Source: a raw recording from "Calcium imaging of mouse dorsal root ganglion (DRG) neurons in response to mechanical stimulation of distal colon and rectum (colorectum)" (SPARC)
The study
The authors record DRG neurons while the attached colorectum is stimulated mechanically (distension, mucosal shear) and then chemically, to characterize colorectal afferents and locate them among thoracolumbar and lumbosacral ganglia.

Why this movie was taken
It is one of many routine recordings, not chosen for its content. Live ex vivo T13 ganglion, male, 17.2 weeks, saline group. VGLUT2 sensory neurons express GCaMP6f (brighter when calcium rises); widefield. Only a small share of a ganglion's neurons serve the colon. The stimulus, inferred from the file name, is probably graded distension (15 to 60 mmHg); onset times are not recorded. "Lyr2" may mean a focal layer (unsure). Top: fluorescence, reduced in size. Bottom: same field, aligned, each spot's rise over its baseline relative to its surroundings (black none, white 4%), lightly smoothed in space and time; one contrast for the whole movie. It hides field-wide changes; focus shifts, movement or debris can light it up, and rings or crescents during shifts are probably dust. 175 frames, 0 to about 35 s (timing from this mouse's other recordings), one in 12 of 2100 kept, so brief events may be missed. Scale unknown.

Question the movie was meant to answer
Do any neurons in this ganglion change fluorescence during the recording, and if so where, when and how?

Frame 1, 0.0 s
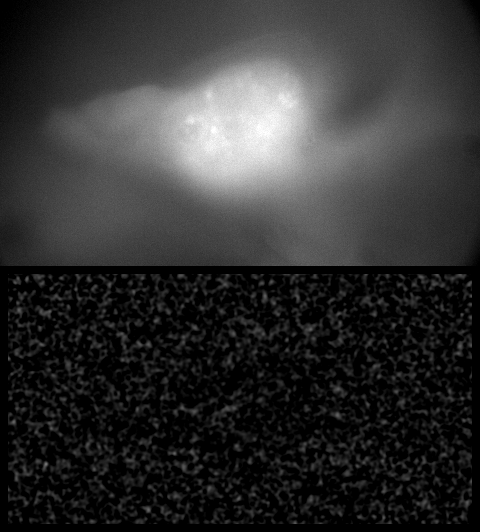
The ganglion holds the cell bodies of sensory neurons whose single axon splits, one branch running to peripheral tissue and the other into the spinal cord. It forms the swollen, bright body here, and the dimmer tissue tapering away at both ends is probably spinal nerve and dorsal root. At T13, a small minority of these neurons would be expected to reach the colorectum. Distension should stretch their endings in the gut wall and open mechanically gated channels. The resulting spikes travel to the ganglion and invade the soma, where voltage-gated calcium channels open and GCaMP6f brightens, typically rising within a fraction of a second and decaying over a second or so. Graded pressure would thus separate low-threshold from high-threshold afferents.

For now the neurons appear quiet. A few somata stand out above the hazy glow of out-of-focus neighbours, but steady brightness may reflect strong GCaMP6f expression, shallow position or higher resting calcium, so it does not show firing. The map of rises over baseline has only weak speckle, similar inside and outside the ganglion, with no soma-sized spot standing out. One frame cannot exclude slow or tonic activity, and whether the distension has begun is unknown.

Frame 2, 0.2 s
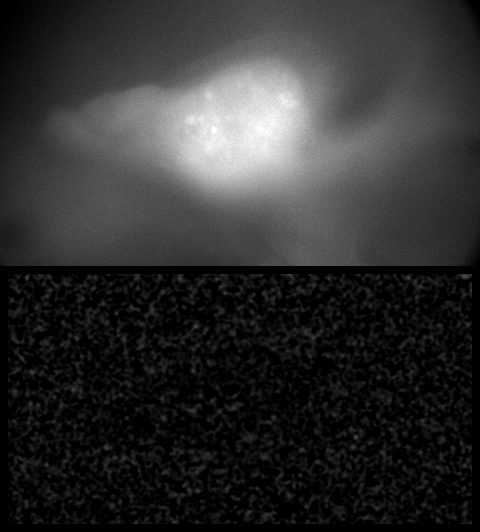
The neurons remain quiet over these 0.2 s. The same few somata stand out in the ganglion at about the same brightness, and none gains a compact, soma-sized rise over baseline. The faint speckle has rearranged and weakened both inside and outside the ganglion, which fits camera noise rather than calcium entry, since an active neuron should keep its signal in one place from frame to frame.

GCaMP6f can brighten within this interval after a burst of spikes, so a strong volley starting just after the first frame would probably have begun to show. A single spike, or firing in a deep soma blurred by its neighbours, could still be lost in the noise. The silence therefore suggests only that no visible neuron is responding strongly yet. It does not show whether the colon is still undistended or these cells simply do not innervate it.

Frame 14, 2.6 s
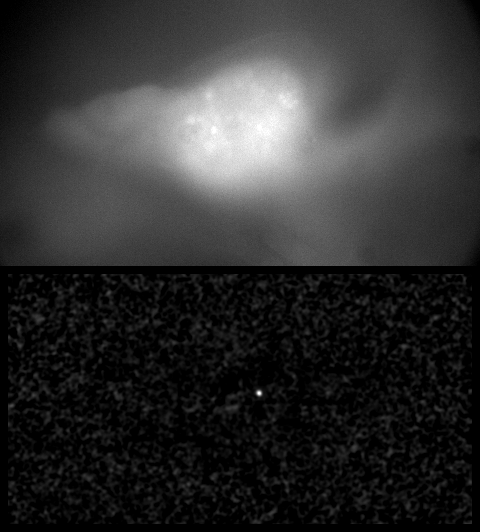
One neuron near the middle of the ganglion is now raising its calcium while its neighbours stay quiet. A soma-sized spot is barely above the speckle at 0.4 to 1.0 s, is clear by 1.4 s and strengthens to about 2.0 s, when its core first touches the map's 4% ceiling; it remains bright at 2.6 s. It stays in one place, and the raw image shows a small bright soma there.

GCaMP6f rises faster than this after a single burst, so a climb lasting a second or more probably reflects repeated spiking, with each spike adding calcium before the last is cleared. Temporal smoothing softens the onset in the map, but the unsmoothed soma also climbs gradually, then stays roughly level from about 1.4 s. That would fit calcium entry and removal coming into balance at a steady firing rate.

A focus shift should have altered neighbouring somata too, making it less likely. A colonic afferent encoding gut-wall tension would fit, but so would spontaneous firing. Faint, elongated patches nearby were already there before the neuron brightened and have not grown, so they are not second responders.

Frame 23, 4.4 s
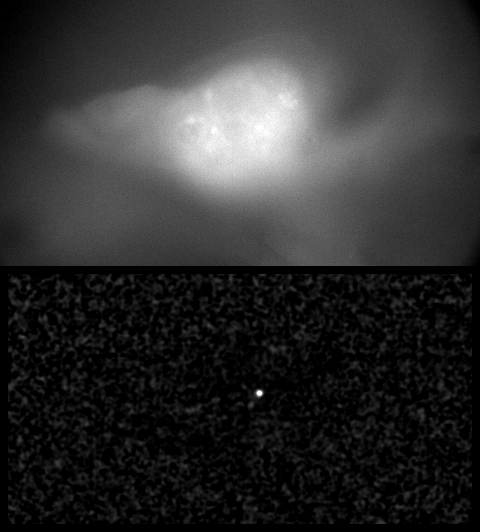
The same neuron is still holding its calcium up, and at about 4.0 s it steps to a higher level while the rest of the visible ganglion stays quiet. Averaged without temporal smoothing, the soma is level until 3.8 s and then about a third brighter, and by 4.4 s its core is back at the map's 4% ceiling, so the map hides the true peak. The map also shows a slight sag between about 3.0 and 3.8 s, but this is not clear in the unsmoothed signal and should not be read as a pause in firing.

GCaMP6f should have lost much of a single burst's signal over these 1.8 s. Calcium must therefore still be entering, most likely because spikes keep invading the soma, and the second step suggests that they now come faster. A slowly adapting stretch-sensitive afferent could behave this way as pressure is held and then stepped up, but an irregular spontaneous firer could too, and without onset times the two cannot be separated.

The faint elongated patches have not strengthened, which weakens them as responders. A dim spot beside the active soma at 4.4 s is only just above noise.

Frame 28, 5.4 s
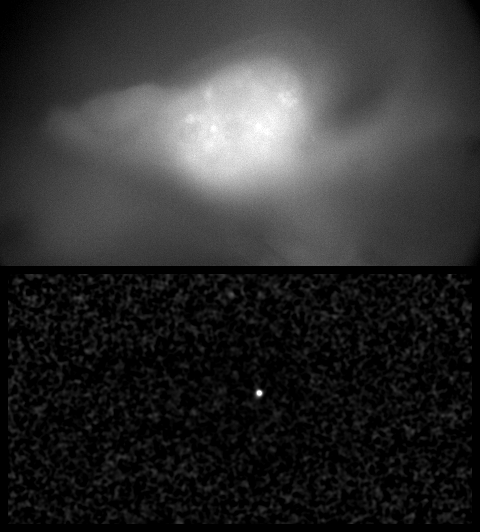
The same neuron keeps its calcium high for another second. Its core is pinned at the map's ceiling throughout, but the unsmoothed soma brightness is about level, so entry and removal seem balanced at the higher level reached at 4.0 s. Elevation has now lasted about four seconds since it first became clear, well beyond what GCaMP6f alone would carry over from one burst. This strengthens the case for continuing spikes, although slow calcium clearance could contribute.

Between 4.4 and 4.8 s the ganglion shifts by a fraction of a soma's width and stays there. Broad faint patches with darker areas beside them cross it at 4.6 to 4.8 s and are gone by 5.0 s. The elongated patches seen since the start disappear with the shift, and the dim spot beside the active soma peaks during it and is fading by 5.4 s. These weak signals therefore mark tissue position rather than calcium in other neurons. The nudge could have come from the gut being handled or distended, but that is a guess. The active neuron had brightened before the shift and stays compact and equally bright through it, supporting a genuine calcium rise. There is still only one convincing responder.

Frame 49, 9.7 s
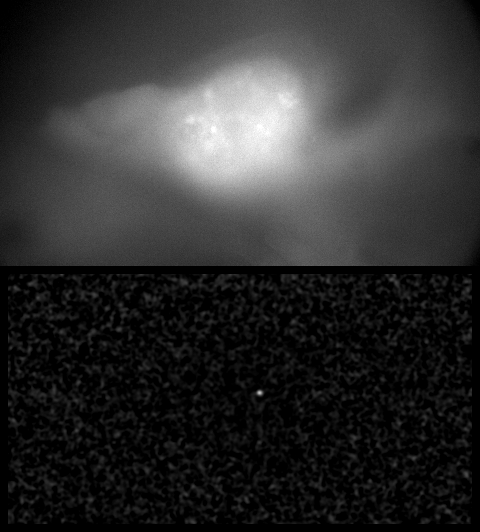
The single active neuron is now losing calcium, as removal overtakes entry. Its unsmoothed brightness holds level until about 8.4 s and then falls. In the map the soma stays at the 4% ceiling but shrinks slightly by 8.2 to 8.9 s, and by 9.7 s even its core is below that ceiling, at about 3%, though still well above the speckle.

Spiking has probably slowed or stopped, letting membrane pumps, exchangers and intracellular stores clear the load. The fall looks slower than GCaMP6f's own decay after a brief burst, suggesting tapering firing or slow clearance of a large calcium load. An afferent adapting to held pressure, pressure being released, or a spontaneous bout ending would all fit. Drifting focus is less likely, since the other bright somata remain similarly sharp.

No second neuron has joined, so if the gut is being stretched, no other visible cell responds detectably.

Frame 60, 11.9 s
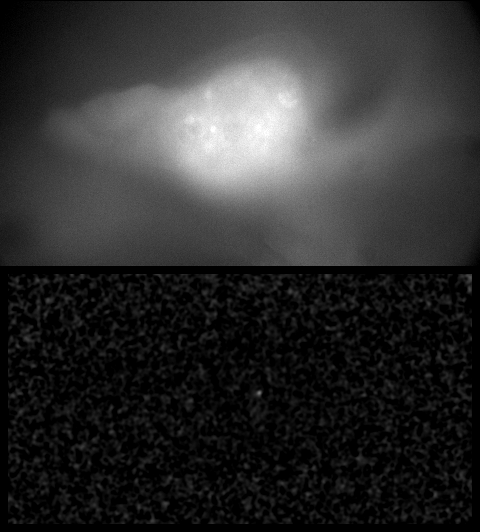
The active neuron keeps clearing calcium, with removal outpacing entry throughout these 2.2 s. Its signal is now below the display ceiling, so the fall can be followed directly: the soma's core drops from roughly 3% above baseline at 9.7 s to about 2% at 11.9 s, still clearly above the speckle. Small wobbles on the way are no larger than the noise, so no new burst is evident.

Losing only about a third in two seconds is slow for GCaMP6f after a brief burst, as the earlier decline suggested. With no visible rebound, sparse residual firing or slow clearance is likely; in other neurons, mitochondria that took up calcium during prolonged firing release it gradually, stretching the tail. This recording cannot separate the two, nor show whether gut pressure has fallen.

No other soma brightens convincingly, and a faint elongated patch beside the neuron remains near noise.

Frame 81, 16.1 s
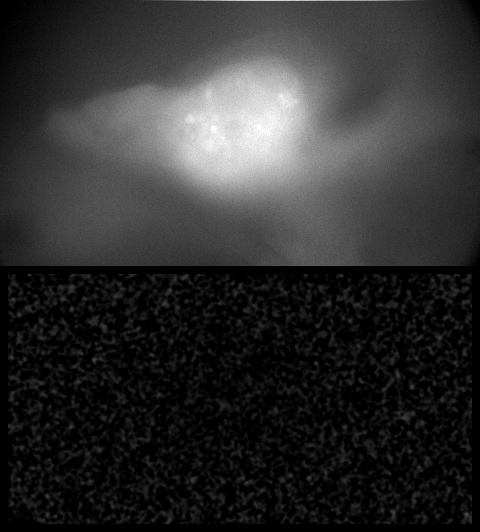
The active neuron keeps clearing calcium, but more slowly, and it has not yet returned to rest. Its soma still stands out weakly through 14.1 s, fades into the speckle at 14.3 to 14.9 s, shows again at 15.1 to 15.5 s and is no longer distinct in the map at 16.1 s. Averaged over several moments, however, the soma remains above its later resting level, at about a third of its plateau.

The brief dip and reappearance need no extra spikes. The imaged ganglion jumps back and forth by a fraction of a soma's width just then, and the realigned, unsmoothed soma shows no matching gap or second burst, so the movement makes the final fade look more abrupt than the clearance really is.

A long, low tail fits calcium being handed back slowly from stores, or sparse residual firing. In other DRG neurons a large load also clears in a faster and then a much slower phase lasting many seconds (PMC6709205). The continuing fall argues against damage or lasting calcium overload. The slow rise, sustained elevation and long decay would suit a stretch response that adapts or ends with pressure release, but a spontaneous bout remains possible. No other soma has responded convincingly.

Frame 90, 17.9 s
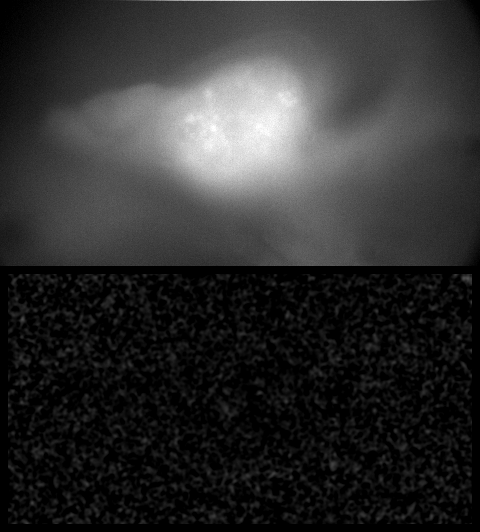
The neuron that responded still holds a small calcium excess, at roughly a third of its plateau, and does not lose more of it over these 1.8 s. The excess is too faint to stand out reliably in any one frame, but it recurs at the same soma when the interval is averaged, and no other spot in the ganglion does the same. The other neurons stay quiet. A faint blotch near the middle at 17.9 s is barely above the speckle and was not there steadily beforehand, so it does not count as renewed firing.

The lack of rebound supports the reading that strong spiking has stopped. What remains may be a slow tail of stored calcium leaking back, or a few spikes just enough to offset removal. If pressure were still held, the cell would have to have largely adapted; if it was released, this is simply the off phase. The bright somata are as sharp as before, so a response as strong as the first would not have been hidden.

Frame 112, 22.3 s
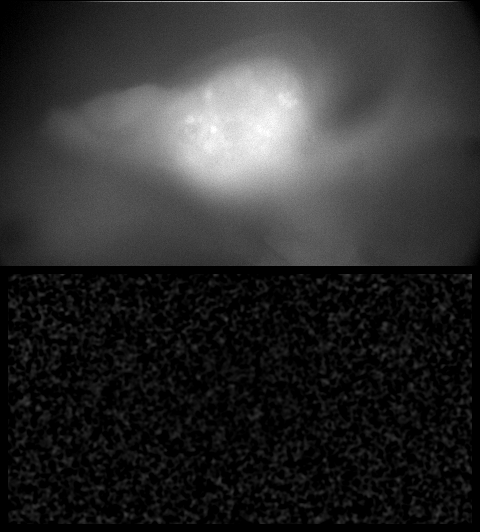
The neuron that responded now finishes clearing its calcium, and the rest of the ganglion stays quiet. Its small remaining excess falls by more than half at about 18.6 s, lingers close to the noise for two or three seconds, and cannot be told from its resting level by about 22 s. The whole episode, from first rise to full recovery, has therefore lasted some 20 seconds, far longer than the strong part of the response. The faint central blotch at 17.9 s is gone by 18.7 s and does not return, so it was not the start of renewed firing.

Returning fully to rest shows that pumps and exchangers could remove everything the cell took in. No second bout has begun, so the neuron does not cycle rapidly between firing and rest, though a longer rhythm or isolated spikes remain possible. If pressure is being stepped upward, neither this cell nor its visible neighbours is following it detectably, so a released or steady stimulus, or a bout unrelated to the gut, would fit more easily. The bright somata keep their pattern and similar sharpness, making a large focus loss an unlikely reason for the quiet.

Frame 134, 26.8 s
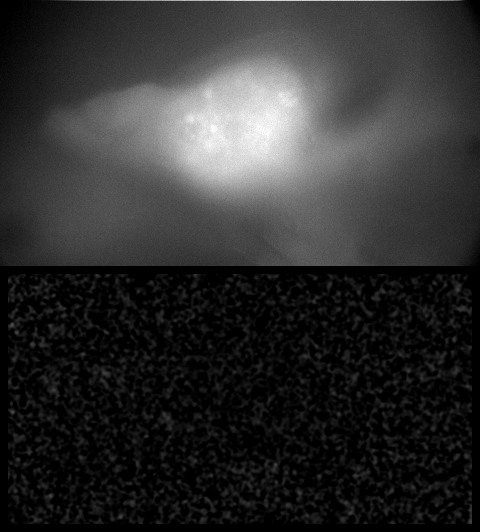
The ganglion stays quiet for another 4.5 s, and the neuron that responded, having shed the last of its excess, stays flat at its resting calcium. No compact, soma-sized rise holds its place. By 26.8 s a few faint patches show at the edge of the ganglion and over the tapering tissue beside it, but they are barely above the speckle and were not held through the preceding moments. They fit noise or slight tissue movement better than calcium entry.

With the slow tail gone, neither lingering indicator signal nor stored calcium is likely to be masking a strong new volley. The neuron itself may be adapted, still in a post-burst hyperpolarization, or simply without a stimulus; the movie cannot say which. Sparse spikes could still go unseen, although the bright somata remain as sharp as before. So far, one cell's single long calcium rise is the only convincing response.

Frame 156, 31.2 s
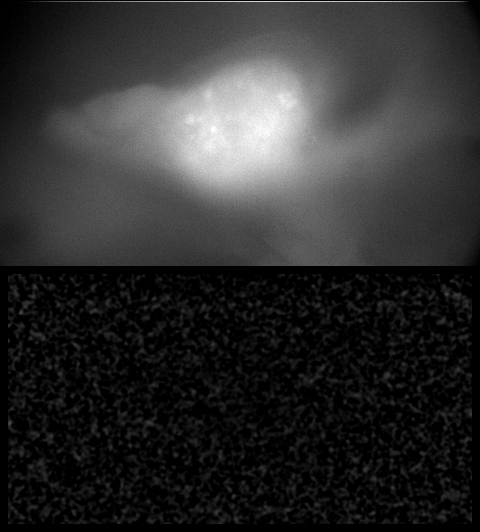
The ganglion stays quiet for another 4.4 s, and the neuron that responded shows no sign of restarting. No soma holds a compact rise over baseline. The faint patches seen at 26.8 s are gone by 27.6 s, and another weak, broad patterning comes and goes at about 28.0 to 28.8 s, supporting the view that these are noise or movement.

The neuron has now rested at baseline for about nine seconds, less than half the length of its whole calcium episode. If this cell were a spontaneous burster, such a pause would not be unusual, and a single bout cannot tell a slow burster from a stretch afferent that adapted or lost its stimulus. If pressure is still rising toward higher steps, no visible neuron is recruited strongly enough to detect, which could simply mean few or none of these cells supply the colon. The brightest somata keep their pattern and sharpness, so a renewed strong response should still show, while sparse spikes or deep cells could be missed.

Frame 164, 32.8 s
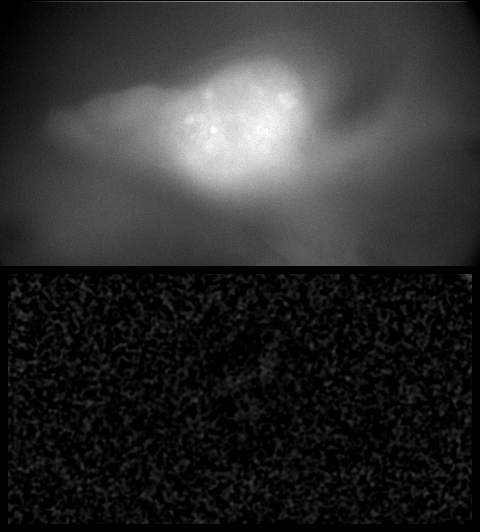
The ganglion shows no convincing new calcium response over these 1.6 s, and the neuron that responded earlier stays near its resting level. At 32.8 s, broad, faint patches appear across part of the ganglion with darker areas beside them, having been absent at 32.6 s. They are larger than a soma, lack a compact core and reach only a small fraction of the first response's strength.

This pairing of weak gains and losses resembles the brief disturbance at 4.6 to 4.8 s, so a slight tissue movement or focus shift is the likeliest cause. Several deep neurons starting to fire together could also give a blurred glow, but that would not readily explain the neighbouring dark areas. The patches would have to persist and sharpen into somata to count as recruitment. Such a nudge might come from the gut being handled or distended, though nothing here ties it to a stimulus.

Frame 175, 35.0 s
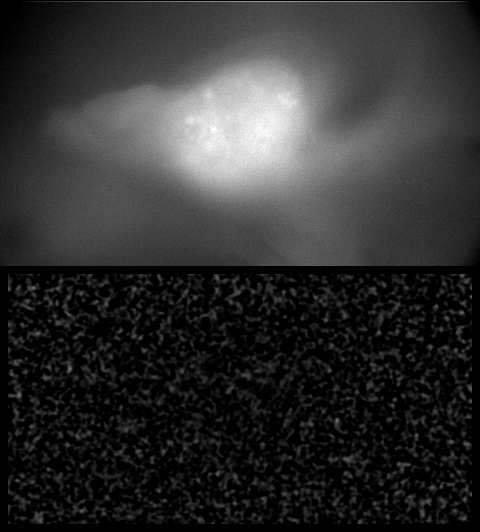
The ganglion ends the recording quiet, with the neuron that responded at its resting calcium. The broad patches at 32.8 s are gone by 33.2 s and never sharpen into somata, which supports a brief movement or focus shift over recruitment of deep neurons. The stronger speckle at 35.0 s appears equally inside and outside the ganglion, so it is not calcium entry; temporal smoothing probably has fewer frames to average at the end.

Across the movie, one neuron near the middle of the ganglion gave a single convincing response: calcium rose from about 0.4 to 1 s, stepped higher at about 4 s, held until about 8.4 s, then cleared along a slow tail that ended by about 22 s, with some 13 s of silence after. Prolonged firing that adapted or lost its drive is the likeliest cause. Such sparse activity fits a ganglion where few cells supply the colon, but without pressure timing this cell cannot be called a colonic afferent, and weakly firing or deep neurons may have been missed.

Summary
Sensory neurons of the T13 ganglion carry signals from peripheral tissue to the spinal cord. When spikes invade a soma, voltage-gated channels admit calcium and GCaMP6f brightens; pumps, exchangers and stores then clear the load. In this recording the neurons began quiet. One soma near the middle of the ganglion started raising its calcium at about 0.4 to 1.0 s, was clear by 1.4 s, and first touched the map's 4% ceiling at 2.0 s. It stepped about a third higher at 4.0 s and held that level until about 8.4 s. It then fell, to roughly 3% at 9.7 s and 2% at 11.9 s. By 16.1 s it was no longer distinct in the map, but averaging shows about a third of the plateau remaining until about 18.5 s and recovery by about 22 s. So long a response probably reflects repeated spiking that slowed or stopped, with slow clearance stretching the tail. Every other visible neuron stayed without a convincing response, and the active one did not restart by 35.0 s. The faint patches and the dim spot beside the soma vanished with a small displacement of the ganglion at 4.4 to 4.8 s, so they are not responders; broad, faint changes at 32.8 s also fit movement or focus shift.

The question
Yes: one neuron changes its fluorescence. It lies near the middle of the ganglion, and its calcium rises from about 0.4 to 1 s, stays high to about 8.4 s and returns to baseline by about 22 s. The 0.0 s frame shows no soma-sized rise, 4.4 s shows a compact one, and 26.8 and 35.0 s show none. The movie answers where, when and how clearly for this strong response; the map's ceiling and the out-of-focus glow hide its true size. It answers only partly for the whole ganglion, because deep cells, weak firing, brief events between kept frames and field-wide changes could be missed. It cannot show that the neuron supplies the colon, since stimulus onset is unknown.

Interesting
1. The active neuron took more than a second to build its calcium and over ten seconds to clear it. This may mean sustained, then tapering firing, or slow return of calcium from stores; in other DRG neurons recovery from a load also has a slow phase of many seconds (PMC6709205). I am confident of the slow time course but not its cause. Recording spikes alongside calcium, then blocking mitochondrial uptake, would separate them.

2. The neuron's calcium rose in two steps, levelling off at about 1.4 s and stepping up again at 4.0 s, before the ganglion moved. The second step could reflect faster firing from added drive, such as a pressure step or gut contraction. The levels are about three seconds apart, whereas a published protocol of this kind used 5 s pressure steps (PMC6513768), so they need not mark two of them. Confidence is moderate for the step and low for its cause. Synchronised pressure and repeated distensions would test it.

3. The same soma stayed silent in a companion recording of this ganglion at the same focus during mucosal shear. This would suit a muscular stretch afferent, which responds to distension but not to shear, but a spontaneous bout that happened to fall in this recording would look the same. Another probable distension recording, focused at a different depth, shows no response there, though the soma is hardly resolved in it. Confidence is low. Repeating distension and shear at this focus would settle it.

